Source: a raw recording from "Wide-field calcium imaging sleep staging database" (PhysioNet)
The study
A collection of GCaMP recordings from 12 mice at 16.81 Hz, in 10 s epochs that the authors scored as wake, NREM sleep, REM sleep or artefact. The exact mouse line is not given.

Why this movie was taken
It is one minute of one recording of mouse Ms11, picked to hold a change of scored state if there was one, not for what it shows; it may be uneventful. The authors scored 0-30 s as REM sleep and 30-60 s as awake. The single panel is live widefield imaging of the whole dorsal cortex, front apparently up, black outside the brain. Grey level reports the GCaMP calcium signal as processed by the authors: mid-grey baseline, white +1.9%, black -1.9%, one contrast throughout. There are 504 frames from 0 to 60 s, each the mean of 2 (about 0.12 s per frame). Frames are enlarged 4-fold; scale not recorded. Single cells are not resolved. The whole-brain mean appears to have been removed, so shared slow waves are hidden and regions can look opposed. No stimulus is mentioned.

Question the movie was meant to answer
Does the spatial pattern or timing of cortical calcium signal differ between the scored states, and if so, where and when?

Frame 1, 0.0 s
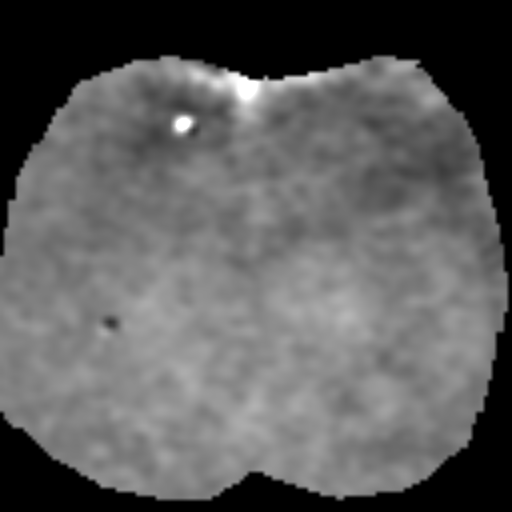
The mouse is in scored REM sleep, and its dorsal cortex shows a shallow front-to-back imbalance: frontal and lateral frontal cortex, probably motor and anterior somatosensory areas, sit slightly below the cortex-wide mean in both hemispheres, while parietal and posterior cortex sit near or just above it. Because that mean appears to have been removed, the frontal dip may mean less activity there or more elsewhere.

The sheet spans frontal motor areas, lateral somatosensory cortex, midline retrosplenial cortex and posterior visual cortex. When neurons fire, calcium enters and GCaMP brightens, so each patch pools many cell bodies and neuropil, smoothed by the sensor's slow decay. Thalamic input, corticocortical and callosal connections, and brainstem and basal forebrain neuromodulators set the patterns. In other work, REM combines high cholinergic tone with near-silent noradrenergic cells and muscle atonia, and retrosplenial cortex can be strongly active; waking restores noradrenaline, movement and sensory input.

The recording asks whether regional balance or timing changes at the scored awakening near 30 s. One frame cannot show timing. The intense signal at the frontal midline and the tiny isolated spots are probably vascular, edge or surface effects, so I would not read them as cortical activity.

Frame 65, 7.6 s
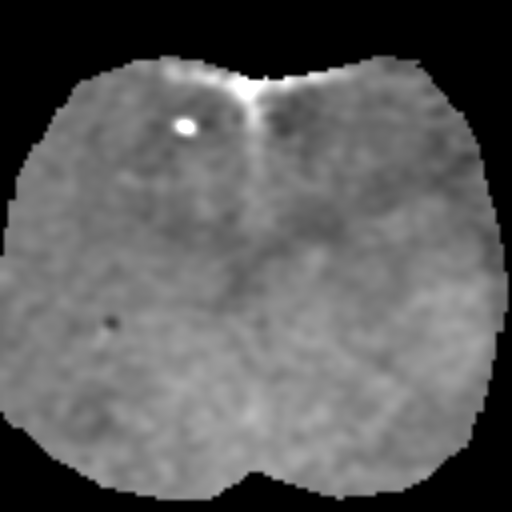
The cortex keeps its front-low, back-high balance through these first seconds of scored REM, while its strength flickers several times a second and the relatively active part of posterior cortex shifts. Near 1.3 s a parietal patch, probably posterior somatosensory or association cortex, rises above the mean in the hemisphere without the frontal bright spot, with a weaker counterpart opposite. By 3.8-5.1 s the emphasis there is more lateral, perhaps in lateral somatosensory or auditory cortex. Medial sensorimotor cortex meanwhile sinks from the mean to about 0.4% below it. The contrast roughly halves at 5.4 and 6.0 s but recovers within about 0.3 s each time, so these are flickers rather than a lasting softening. Changing thalamic and corticocortical drive could produce this, with callosal links favouring the mirrored patch.

The posterior midline, probably retrosplenial cortex, stays below its neighbours, so strong REM activation there is not evident, although removing the mean could mask it. The frontal midline signal dips near 1 s, returns by 3 s, weakens again near 6 s and by 7.6 s extends back as a narrow line, fitting blood-volume change or slight movement around the sagittal sinus better than neuronal activity.

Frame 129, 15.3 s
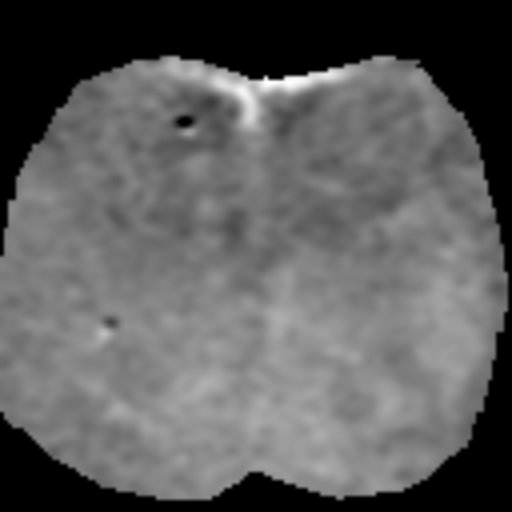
Still in scored REM, the cortex holds its front-low, back-high balance at about the same average strength, while the balance flickers strongly from moment to moment. Parietal and posterior cortex, probably association and visual areas, rises above the mean in both hemispheres throughout, with lateral cortex most prominent in the hemisphere without the frontal spot. The contrast peaks near 12.6 s and is only about a third as strong at 13.5 s, then recovers. Fluctuations this quick are probably rapidly varying thalamic and cortical drive shared through callosal links, riding on a steadier background. In mice, theta and breathing-linked field rhythms both reach neocortex in REM (PMC5915406), but the indicator and frame rate are too slow to say whether either is involved, and blood pulsation could contribute.

Midline cortex, probably retrosplenial, stays below the two raised regions for most of this time and comes close to them only in brief moments such as 15.3 s, so preferential retrosplenial activation is still not evident.

The frontal spot declines steadily from high to low between about 8 and 15 s, crossing the baseline near 11-12 s. A gradual blood-volume change or slow drift of the brain fits that better than a twitch.

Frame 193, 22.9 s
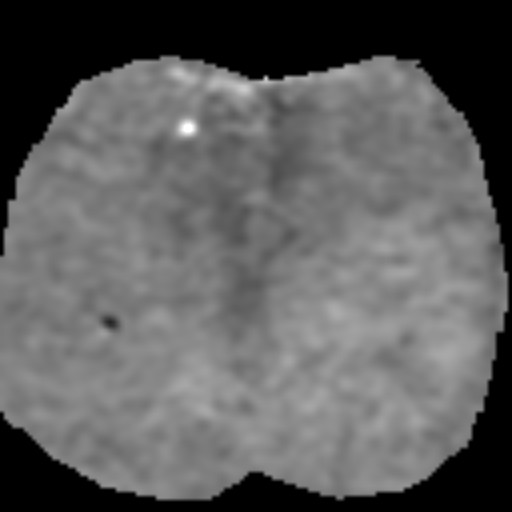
Still in scored REM, the cortex keeps the same regional pattern but weakens it at 17-20 s, strengthens it at 20-22 s and weakens it again by 22.9 s, with a rapid flicker on top. Parietal and anterior visual cortex, with lateral somatosensory or auditory cortex, rises above the mean in both hemispheres, more widely in the one without the frontal spot. The pattern is nearly flat at 19.3 s, clear at 19.6 s, nearly flat at 19.8 s and clear again at 20.0 s. Because both hemispheres flicker together while midline and medial frontal cortex moves the other way, shared thalamic drive with callosal coupling is plausible. In other mice, posterior activation in REM is also intermittent and larger during phasic REM with facial movements (PMC9653484), though no face or muscle record shows twitches here.

The slower weakening has a possible vascular part: the frontal midline signal falls below baseline near 17-18 s and recovers as the pattern strengthens, and the frontal spot returns from low to high around 16.5 s.

At 21.6 s frontal medial and midline cortex, probably secondary motor, cingulate and anterior retrosplenial, falls well below the mean, and a weaker midline dip persists at 22.9 s. That again gives no sign of preferential retrosplenial activation, although sinus blood volume and mean removal could deepen the dip.

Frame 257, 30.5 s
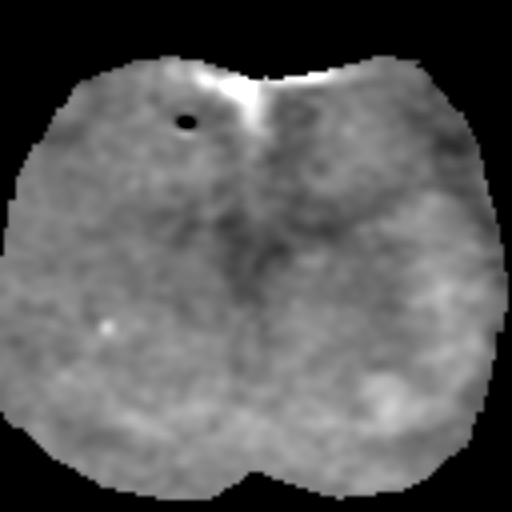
The cortex slowly redistributes its REM pattern toward lateral and far posterior areas over the last seconds before the scored awakening, without any abrupt switch. At 24-26 s parietal and anterior visual cortex still rises in both hemispheres over a low midline and medial sensorimotor cortex, about as strongly as earlier in REM and flickering as before; the flat moment at 24.2 s lies between clear ones at 24.0 and 24.4 s. The medial parietal excess then halves by 29-30 s in the hemisphere without the frontal spot, while a compact posterior-lateral visual patch there climbs steadily from about 0.3% to 0.75% and the lateral band holds. Lateral frontal cortex on that side sinks from about 0.3% to 0.7% below the mean. Drive may be shifting laterally, but a drift over several seconds also suits changing blood volume. In other work, arterioles dilate slowly through REM and constrict within seconds of waking (PMC7758068).

The frontal spot declines to low by 25.5 s and the frontal midline brightens and stays bright. At about 28.2 s the smaller lateral spot switches from low to high within about 0.3 s and stays there, as a small lasting brain shift could cause, perhaps a REM twitch. At 30.5 s no distinct new wake pattern has appeared.

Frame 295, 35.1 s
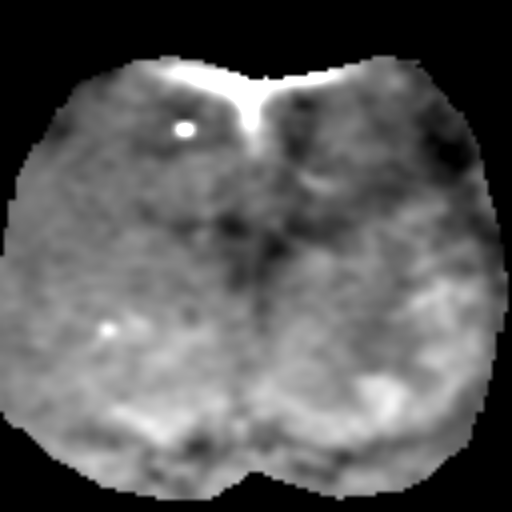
The cortex carries its late-REM pattern across the scored awakening almost unchanged, then strengthens it by about half from 33.5 s. Until 32.8 s, lateral cortex and the posterior-lateral visual patch stay modestly raised in the hemisphere without the frontal spot, the patch still slowly climbing. By 35.1 s visual and adjoining posterior cortex is raised in both hemispheres, while midline and medial sensorimotor cortex and lateral frontal cortex fall further below the mean. The rapid bilateral flicker of the REM pattern also continues, so the score has changed before the network behaviour has.

Arousal may be driving the increase: returning noradrenaline and sensory input could recruit posterior cortex. Much of it may not be neuronal, however. Lateral frontal cortex in the frontal spot's hemisphere jumps above the mean at 33.4 s and drops back by 34.0 s, and the spot flips from low to high at 33.9 s within one frame, as expected if body movement displaces the brain. Fine curved frontal lines follow, and the posterior margin first darkens at 34.7 s on the side opposite the spot, then becomes mottled on both sides. Arteriolar constriction on waking, known from other work to follow within seconds (PMC7758068), could raise fluorescence over the same period.

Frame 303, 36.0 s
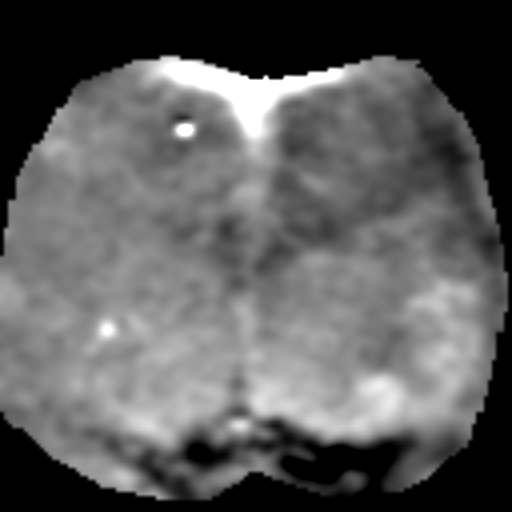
The cortex holds its early-wake pattern, with the posterior-lateral visual patch and lateral band still raised in the hemisphere without the frontal spot. Their steadiness while the margin changes beside them suggests a more sustained source, plausibly neuronal calcium smoothed by GCaMP's slow decay, although slow blood-volume change remains possible.

The posterior margin, probably over the transverse sinuses and their confluence, behaves differently: it darkens at 35.4 s, recovers at 35.5 s, darkens at 35.7 s, partly recovers, then falls much further at 36.0 s. Such reversals within about 0.15 s are too fast for ordinary GCaMP decay or arteriolar dilation. Brain movement or venous pressure changes from breathing or body movement fit better, strengthening the movement reading; the frontal spot's intermittent dark rim also fits small shifts.

At 36.0 s a narrow line brightens along the midline, cutting through the weakening medial sensorimotor dip. Its abruptness and sinus-like shape argue against retrosplenial activation.

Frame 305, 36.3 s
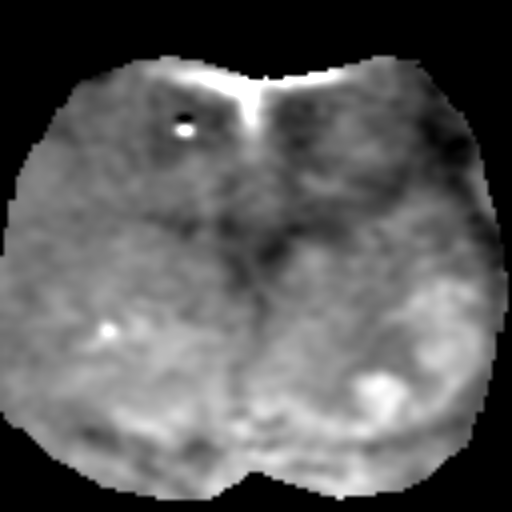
The posterior-lateral visual patch, in the hemisphere without the frontal spot, stays strongly active relative to the rest of cortex and brightens slightly, from about 1.35% to 1.6% above baseline between 36.0 and 36.3 s, while the lateral band beside it holds steady. A brief extra burst of spiking there is possible, but the step is little more than the patch's usual frame-to-frame variation, so I would not infer one. The dark posterior margin meanwhile recovers almost completely. That recovery should raise the cortex-wide mean and make other areas look lower, so mean removal does not create the patch's high level. No equally compact patch appears opposite, where visual cortex is raised more diffusely, so any drive is stronger on one side; a one-sided vascular source or movement remains possible.

The margin's rapid rebound again fits a passing shift or venous pressure pulse. The narrow midline line fades with it, supporting its non-neuronal origin. Medial sensorimotor and lateral frontal cortex sink again, but the rising mean and edge movement could contribute, so a true drop in firing there is uncertain.

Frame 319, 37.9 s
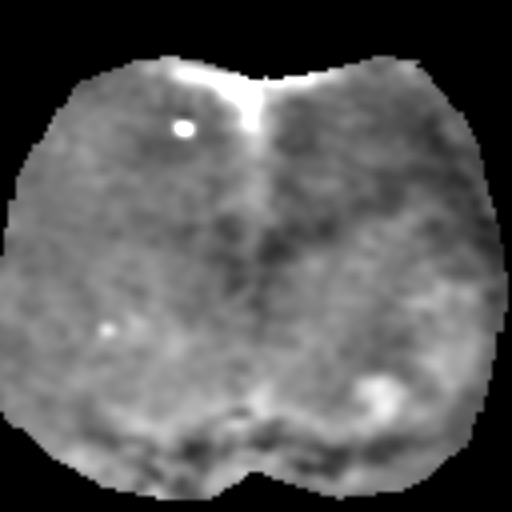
The cortex sustains its early-wake pattern at a plateau. The posterior-lateral visual patch averages about 1.5% above baseline, its smoothed peak falling near 37.3 s, and the lateral band remains at about 0.6%. Both dip for single frames, as at 36.5 and 37.9 s, but these match the ordinary flicker and do not mark a decline. Lateral frontal cortex in the same hemisphere does become shallower, from about 1.6% to 1.1% below the mean, as expected if movement is easing there or local drive is returning.

The patch's persistence favours sustained local activity over a brief burst, although its smooth multi-second time course and compact, fixed outline also allow a local blood-volume source.

The posterior margin in the patch's hemisphere plunges at 36.7 s, and the superior sagittal sinus region then brightens along the midline to the posterior confluence at 36.8-37.0 s. As the line retreats, the margin darkens again, less deeply, at 37.3 s. With the frontal spot's dark rim coming and going, this sequence suggests movement or venous pressure changes, not retrosplenial firing.

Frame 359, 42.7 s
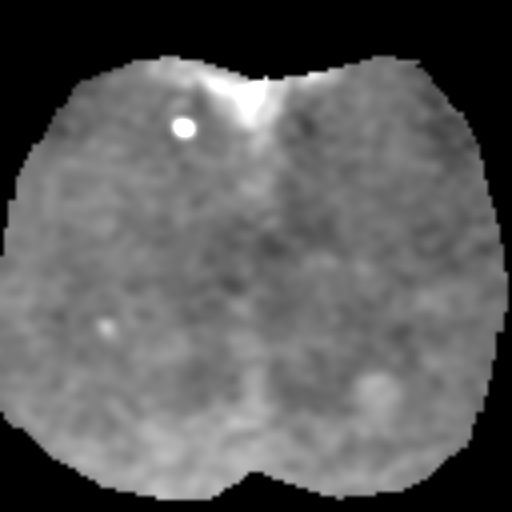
The cortex holds its early-wake pattern until about 40 s, then lets it go while still scored awake. The posterior-lateral visual patch stays near 1.5% through 39.5 s and has lost half its rise by 41.2 s; the lateral band sinks almost to the mean by 42.7 s. Parietal or anterior visual cortex opposite stays diffusely raised longer, and medial sensorimotor cortex remains well below the mean, so the parts of the pattern do not fade in step. Lateral frontal cortex climbs back at the same time.

A drive linked to arousal or movement is probably waning. The fade takes several seconds, far longer than a single GCaMP transient, so firing may be subsiding gradually, though blood volume returning to its waking level could follow the same course.

At 39.1-39.4 s both posterior margins and lateral frontal cortex in the frontal spot's hemisphere dip sharply and recover, probably another body movement. The margin is then quiet by 40.3 s, before the patch has faded, which further separates the two signals. This pattern therefore looks like a transient near awakening rather than a steady wake signature. The posterior midline rise at 42.7 s could be sinus or retrosplenial.

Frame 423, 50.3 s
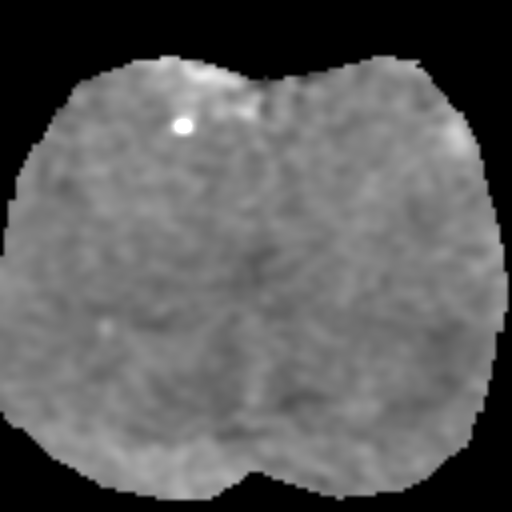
The cortex loses both features of its REM and early-wake behaviour as scored wake continues: the front-low, back-high balance and its rapid bilateral flicker. The visual patch falls to about 0.2% by 46.5 s and reaches baseline near 49 s, while lateral frontal cortex climbs from about 0.6% below the mean to above it. By 49-50.3 s the balance has turned over, with parietal and anterior visual cortex slightly below frontal cortex, though the far posterior margin remains raised. Over the same seconds the joint flicker of posterior-lateral cortex against the midline drops to about a third of its REM size. Shared drive to posterior cortex has probably subsided; mean removal could make the frontal recovery partly a mirror image of the posterior loss, but would not remove the flicker.

A small midline dip near the medial sensorimotor-retrosplenial border outlasts the wider pattern, holding near 0.5% until about 48 s and filling by 50.3 s. Local activity or sinus blood volume could cause it.

The lateral frontal edge rises in the frontal spot's hemisphere at about 47-49.5 s and opposite from 48 s, where it stays high at 50.3 s. Orofacial sensorimotor activity during waking movement is possible, but edge shifts or surface vessels could look the same. The frontal midline signal shrinks, consistent with falling sinus volume or less displacement.

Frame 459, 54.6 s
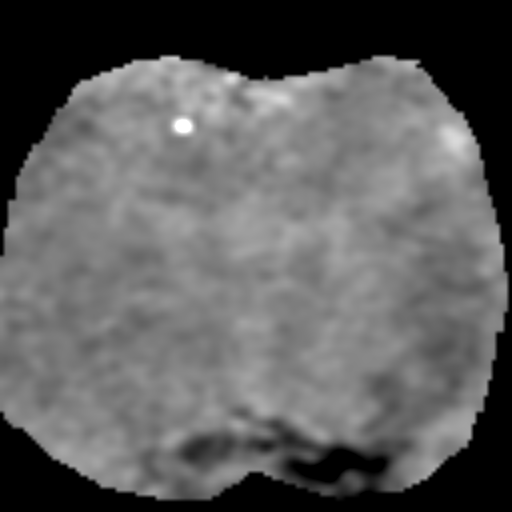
The cortex stays in its later-wake balance, now a shallow reversal of the REM and early-wake pattern: parietal, lateral and visual cortex lies slightly below frontal cortex from 50.3 s on. In the hemisphere without the frontal spot, the posterior-lateral visual patch deepens from about 0.15% below baseline to 0.4-0.5% by 53 s and remains low, while medial sensorimotor cortex rises to the mean. A lasting fall in local drive is plausible, although a haemodynamic dip or a changed blood-volume baseline is possible. The lateral frontal edge opposite the spot peaks near 51 s and subsides. Rapid flicker of the posterior network stays weak throughout.

From 54.5 s the posterior margin, until then slightly raised, darkens sharply, first in that same hemisphere and by 54.6 s around the sinus confluence too. As at 36.0 s, its speed and vessel-like outline fit movement or a venous pressure change better than neuronal silence.

At 54.6 s medial sensorimotor and parietal cortex sits at or slightly above the mean while lateral and posterior-lateral visual cortex lies below it. The lateral low was already present before the margin moved, so the margin event does not explain it.

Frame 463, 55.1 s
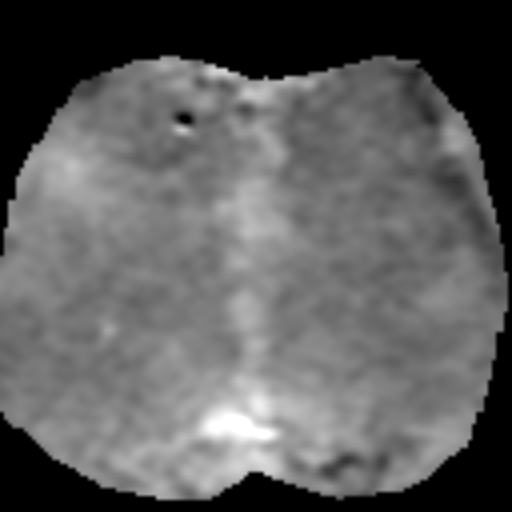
The venous sinuses, rather than the cortical networks, probably dominate this half second of scored wake. The superior sagittal sinus region brightens at 54.9 s, becomes a continuous line reaching the posterior confluence at 55.0 s, then breaks up by 55.1 s while the confluence stays bright. Fine curved side lines, probably bridging veins, appear with it. The frontal spot shrinks and flips to a dark-bright pair, and the dark posterior margin largely recovers only at 55.1 s. A small brain shift with venous pressure or volume change, probably from body movement, fits this better than retrosplenial firing. Blood absorbs light, so less of it could raise the signal; in other mice, total haemoglobin in large midline draining veins falls early in voluntary locomotion (PMC11931294).

The posterior-lateral visual patch stays mostly below baseline, moving between about 0.2% and 0.4% low while the margin is dark, and reaches baseline only for a moment at 55.1 s. Lateral frontal cortex in the spot's hemisphere rises modestly by 55.1 s, perhaps orofacial somatosensory activity, but movement at the opposite edge makes that uncertain.

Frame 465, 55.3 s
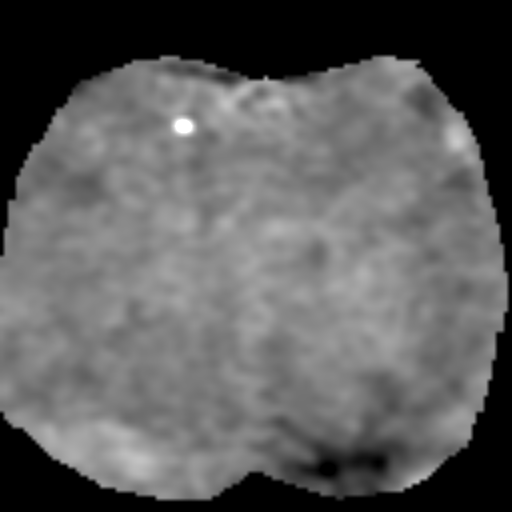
The venous sinuses and dural or bridging veins probably still dominate the signal, as the brain shifts again during scored wake. The superior sagittal sinus line and bright confluence vanish by 55.2 s, leaving the posterior margin modestly raised on both sides. By 55.3 s that margin falls steeply in the hemisphere without the frontal spot, with thin dark branches reaching forward toward visual cortex, while the opposite margin stays raised. A one-sided, vein-like reversal within about 0.12 s fits displacement or a venous pressure pulse better than silenced visual neurons. The frontal spot flips to high by 55.2 s and the frontal edge darkens at 55.3 s, supporting movement.

Lateral frontal cortex in the spot's hemisphere loses its rise and dips slightly by 55.3 s, so my orofacial reading at 55.1 s now looks doubtful. Medial sensorimotor and parietal cortex lifts slightly, mainly in the dark-margin hemisphere; mean removal could contribute, so I would not infer new firing. No distinct wake pattern emerges.

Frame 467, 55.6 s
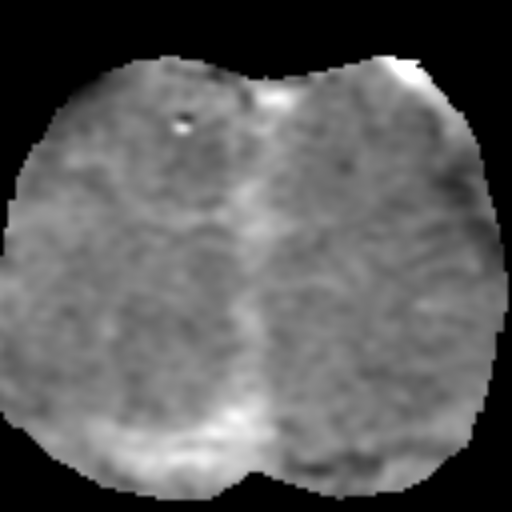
The brain probably tilts or slides sideways during scored wake while its venous sinuses change blood content. The superior sagittal sinus region brightens again, first near the frontal midline and at the posterior confluence at 55.5 s. By 55.6 s it forms an almost continuous line, joined to a bright transverse-sinus band in the frontal spot's hemisphere. Because both ends rise before the middle fills, a simple front-to-back spread, as at 54.9-55.0 s, is not a fixed feature.

The opposite posterior margin recovers only partly and stays dark, and the two frontal-lateral edges diverge, one strongly high and the other low. A venous pressure change alone should affect both sides more equally, so displacement fits these asymmetries. The midline lacks a strong dark flank, so reduced sinus blood may contribute there.

Medial sensorimotor and parietal cortex has already lost its slight lift by 55.5 s, supporting caution about new firing. Fine curved lines across lateral cortex probably mark shifted surface vessels, so no neuronal wake pattern can be separated here.

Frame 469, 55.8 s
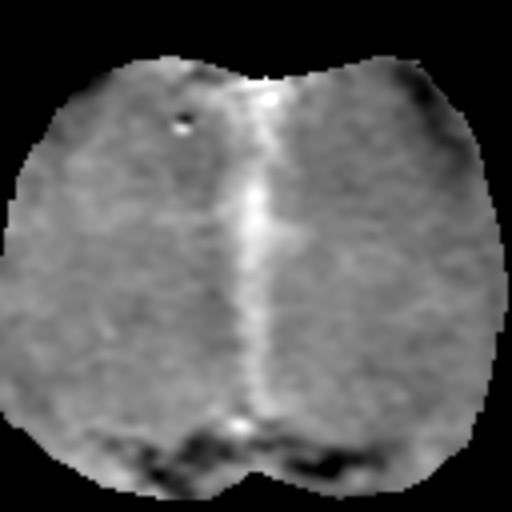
The venous sinuses probably still dominate during scored wake, and the superior sagittal sinus now parts company with the posterior sinuses. Its line strengthens at each step from 55.6 to 55.8 s, becoming continuous and brightest over the medial sensorimotor region, where a short side branch suggests a bridging vein. A progressive fall in absorbing blood could do this; retrosplenial firing would not explain a narrow line running on into frontal cortex.

The posterior margin in the frontal spot's hemisphere stays raised at 55.7 s while the opposite side recovers, then both darken by 55.8 s, sparing a small spot at the confluence. The frontal spot keeps its dark-bright pair, so a uniform slide is unlikely; local tilting or venous refilling fits better. With both frontal edges also dark, my sideways-shift reading at 55.6 s cannot cover this step.

Lateral frontal cortex in the spot's hemisphere rises at 55.7 s and softens by 55.8 s, too briefly to assign to firing. The remaining cortex stays nearly flat.

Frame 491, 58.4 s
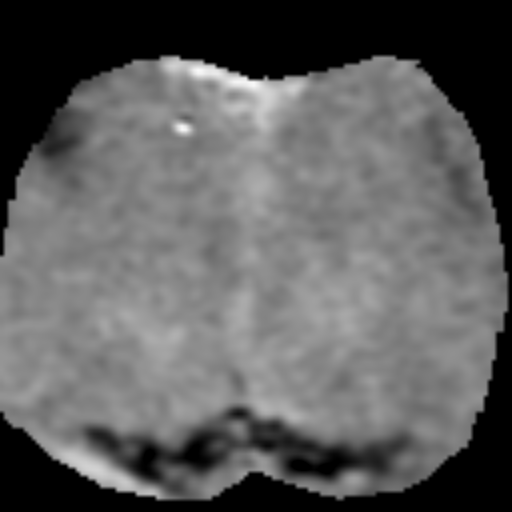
The superior sagittal sinus region surges twice and then gives up its bright signal in scored wake, while the posterior sinuses stay dark. The midline line peaks at about 55.9 s, weakens by 56.3-56.6 s, surges along its length at 56.8-57.2 s, then nearly disappears by 57.6 s. Repeated falls in absorbing blood followed by refilling would fit this, as would brain movement; a loss of most of the signal within 0.5 s does not suit retrosplenial firing.

The posterior margin is dark at every moment from 55.8 to 58.4 s, so the brief pressure pulse I favoured for earlier dips does not fit here; lasting displacement or greater transverse-sinus blood volume is more likely. Lateral frontal cortex sinks by more than 1% on both sides around 57.2-57.5 s and then recovers partly, unevenly, as the frontal spot slowly loses its dark half, favouring some displacement.

Parietal cortex rises in both hemispheres, first in the frontal spot's hemisphere from about 56 s, then opposite from about 57 s, and stays 0.3-0.4% above the mean at 58.4 s. It began while the midline was bright, so the midline's collapse and mean removal do not explain it; the deep edge and margin losses could contribute, and weak bilateral drive is possible. The visual patch region rises modestly with it, but its compact early-wake form does not return.

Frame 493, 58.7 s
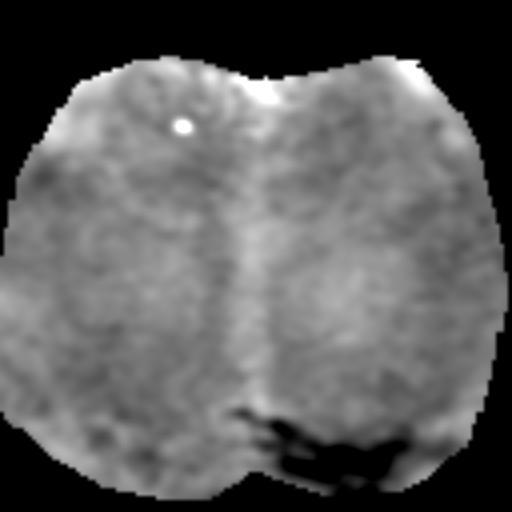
The brain probably shifts again in scored wake, and its venous sinuses swing in opposite directions on the two sides. By 58.6 s the posterior margin in the hemisphere without the frontal spot jumps from dark to near or slightly above baseline, then by 58.7 s plunges below its 58.4 s level, while the opposite margin steadily recovers. Lasting transverse-sinus filling, which I allowed at 58.4 s, does not suit so fast a reversal; displacement fits better, as the frontal spot also turns from a dark-bright pair to wholly high and both lateral frontal edges rise.

The superior sagittal sinus region loses its faint line by 58.6 s, then brightens from frontal midline to confluence by 58.7 s. This again fits movement or less absorbing blood, though its width leaves some retrosplenial contribution possible.

Parietal cortex in the dark-margin hemisphere stays modestly raised as that margin swings both ways, so mean removal alone does not explain it, and weak local drive is plausible. Parietal cortex opposite, however, falls from about 0.4% above the mean to slightly below it within this quarter second, and visual cortex on the dark-margin side drops too. Such quick, uneven losses during displacement make any regional reading here uncertain. The early-wake visual patch remains absent.

